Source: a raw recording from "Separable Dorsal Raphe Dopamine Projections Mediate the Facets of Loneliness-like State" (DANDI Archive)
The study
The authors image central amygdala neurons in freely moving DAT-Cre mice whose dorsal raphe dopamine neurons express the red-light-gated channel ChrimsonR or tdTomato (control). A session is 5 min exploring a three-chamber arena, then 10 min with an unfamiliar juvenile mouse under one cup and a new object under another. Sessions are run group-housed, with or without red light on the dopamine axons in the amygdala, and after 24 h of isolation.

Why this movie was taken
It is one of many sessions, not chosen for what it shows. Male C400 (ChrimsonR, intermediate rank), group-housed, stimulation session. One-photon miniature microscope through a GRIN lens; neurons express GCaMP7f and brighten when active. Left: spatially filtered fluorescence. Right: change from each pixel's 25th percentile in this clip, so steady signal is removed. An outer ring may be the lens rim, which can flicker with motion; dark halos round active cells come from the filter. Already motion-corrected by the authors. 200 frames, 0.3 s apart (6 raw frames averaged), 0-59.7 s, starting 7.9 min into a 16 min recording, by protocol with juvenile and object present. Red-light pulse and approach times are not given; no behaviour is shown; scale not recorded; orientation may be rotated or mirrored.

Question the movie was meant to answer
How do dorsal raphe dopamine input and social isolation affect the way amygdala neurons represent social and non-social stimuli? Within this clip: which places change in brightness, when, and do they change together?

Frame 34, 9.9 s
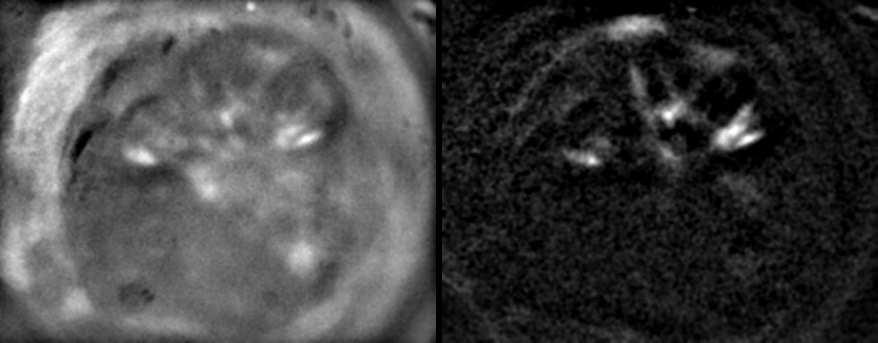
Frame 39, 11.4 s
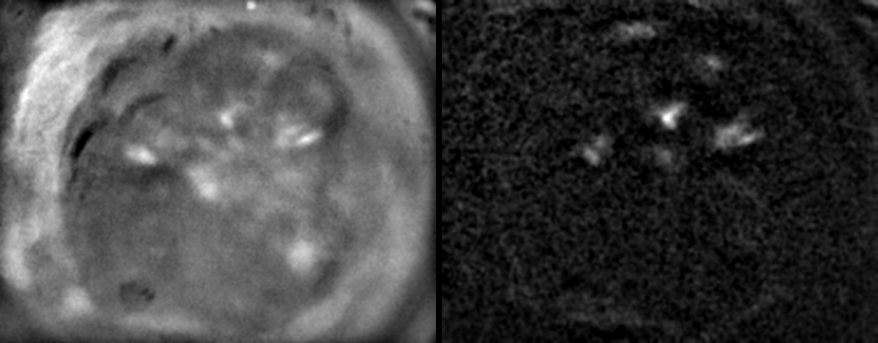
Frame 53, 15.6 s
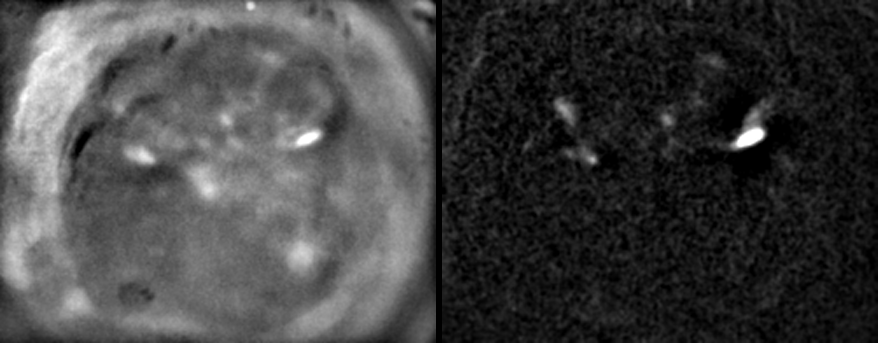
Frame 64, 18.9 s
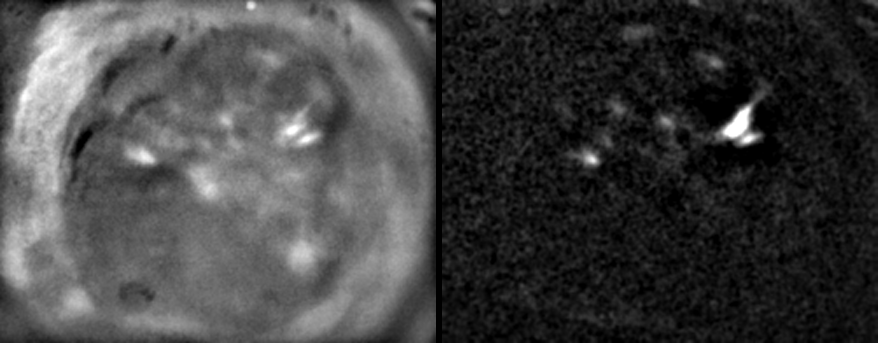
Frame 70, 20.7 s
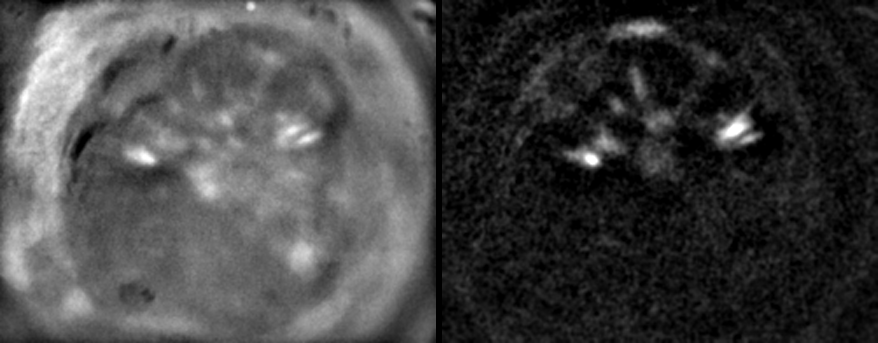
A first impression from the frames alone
The two regional events may be peaks of one active epoch lasting about 12 s. Seen: after the 9.9 s recruitment the central site never clearly returns to baseline. It is still visible at 13.5, 15.6, 16.8, 18.9 and 20.4 s. A small site above the right pair, hardly treated in the notes, is also visible at 11.4, 13.5, 15.3-16.8, 18.6-18.9 and 20.4-20.7 s and is nearly gone by 22.8 s. The right pair's strong bursts from 15 s on fall inside the same window, and the region then quiets. Known: a transient from one short burst should fade in roughly a second, so signal held for many seconds implies continued firing. Inference: a slow state, such as persistent drive, neuromodulation, arousal or a bout of contact, may hold these cells active between the two peaks. Timescales of this kind matter for asking whether dopamine changes gain rather than triggering single events.

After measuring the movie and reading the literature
Two amygdala spots stay lit between group bursts
In a one-minute clip from a freely moving mouse, 2 of 16 detected spots in the central amygdala stayed bright for about 13 seconds across two group bursts while other cells fired briefly in turn; similar clustering and longer-lasting spots occur in other mice, and no cause was tested.

First, what could not be tested: no behaviour, pulse times, unstimulated session from this mouse, tdTomato control or whole-session traces were available. Cause, and whether this is a brain state, are open.

The reader's observation is there. Two of 16 detected sites, central and upper-right, stay above noise in every 0.9 s bin from 9.9 to 22.5 s; the other 14 do not. Both rise at the 9.9 s volley and fade by about 25 s. Scatter from the bright right pair fails, since neither site rose appreciably when its lower cell jumped by 22 units at 7.5 and 15.3 s. In-plane motion is small and weakly related; axial focus is unmeasured.

Two details change. The central site holds at least two sources: a Y-shaped one that decays after the volley and a spot a few pixels lower that carries the later signal. Because one-photon imaging sums depth, the upper-right site might also be compound. And transients here do not fade in a second; median decay is 2.6 s, with some cells 4-6 s. Much of the 10-15 s signal is plain decay. The later plateaus at the two held sites end with decay constants under 2 s, so continued drive is a fair inference from the fits.

Is it one epoch? Input clusters in a 13 s window beyond shuffling (p=0.001, 12 spaced sites), and in the gap once both volleys are removed (p=0.002-0.012 with the window free). Without the right pair the gap result is 0.025, or 0.089 with slower decay, and only 4 of 10 sites carry it. An upper right-pair cell returned to baseline mid-epoch, one of the reader's refuting conditions. I keep 'clustered bout with staggered cells' and put a unitary held state at 0.15.

The other movies count against anything special. With its own decay constant, clustering appears in 3 of 5 others, one unstimulated; 3 to 5 sites are held together for 12.6 s in all five, more than here. An earlier version with one constant gave 2 of 5, and raw fluorescence none, so the count is method-dependent. The protocol's red light comes every second, too regular to mark one bout by itself.

The passages read in the source paper report cup-aligned responses, not such epochs. The nearest opened paper, PMC9638002, already shows sustained amygdala firing in natural encounters, in rat BLA. What remains new is one central amygdala clip: sound, ordinary, low interest.

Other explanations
1) Slow decay bridging the volleys. Decay here has median tau 2.6 s (IQR 1.8-4.2), up to 4-6 s, not about 1 s. It explains much of the central signal at 10-15 s, not the 15-22 s plateau with a fall near 2 s. As sole cause: 0.1. Caveat: decay can vary with calcium load, and the plateau spot was separated by demixing overlapping sources.

2) Chance overlap of independent cells. Against: shuffles above. For: one clip, one epoch, window chosen after viewing, and the gap test is marginal without the right pair: 0.15.

3) Scatter, halo, focus or motion. Against: step tests, fixed footprints, weak shift correlations. Axial focus is unmeasured: 0.05.

4) Dopamine stimulation. Methods give 8 pulses at 30 Hz every 1 s, so pulse timing alone should not mark one 13 s bout; actual pulses in this clip are not recorded. Clustering and held sites also occur in unstimulated sessions. A constant gain effect is untested: 0.1 as contributor.

5) Contact, arousal or stillness. Untested; in-epoch image motion is only slightly lower (0.20 vs 0.25 px, p=0.10). Prior about 0.6.

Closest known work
NEAREST OPENED: PMC9638002 (passages). Rat basolateral amygdala units rise at contact with social and other stimuli, stay elevated during the event, and about 30% of responsive cells persist for minutes. Same: sustained amygdala activity in naturalistic encounters. Differs: BLA, rat, electrodes, minutes, scored behaviour. Left as new: only that, in one mouse clip, 2 of 16 central amygdala sites stayed on for about 13 s across two volleys.
PMC12316461 (opened): source of the data; cup-aligned responses, no epochs.
PMC9990527 (passages opened): VMHvl population dimension with time constant >50 s in aggression; fast sequential dynamics in mostly GABAergic MPOA. Differs: region and fitted model.
PMC10920863 (passages opened): some rat CeA neurons raise baseline activity with a companion or oxytocin input. Differs: fear task, electrodes.
PMC8202083 (passages opened): CeA-dorsal raphe imaging in pain; mostly zero-lag correlation within a region in the formalin group. Differs: pain, lensless imaging.
PMC10430631 (abstract only): primate amygdala baseline shifts persisting through grooming bouts.

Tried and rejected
Right-pair scatter (rejected). In-plane motion (rejected). Decay alone (rejected for the lower central spot and upper-right site; accepted for much of the 10-15 s central signal). Central site as one cell (rejected). Clustering special to this clip (rejected, 3 of 5 other movies cluster when given their own decay constant; my a check count of 2 of 5 used one constant for all). Most sites held through the epoch (rejected, 2 of 16). A 5 s stimulation comb: dropped, imaging protocol is every 1 s. Low motion: trend only.

PROCESSING: the pixel-wise 25th-percentile baseline affects the right panel only, but my traces also use a clip-based baseline; it cannot make a step at 9.9 s. Six-frame averaging (0.3 s) hides spike timing and could make separate brief bursts look continuous within a bin, not over 13 s. One-photon imaging sums depth, so two stacked cells could look like one held site, as at the central spot; this cannot be excluded for the upper-right site. The 60 s excerpt hides whether such bouts recur. Clipping does not touch the held sites but flattens right-pair and left peaks. Sites are simple detections, not CNMF-E cells; neighbours may share a cell.
Searches found no report of seconds-long spontaneous CeA epochs in titles and abstracts; absence there is weak evidence.

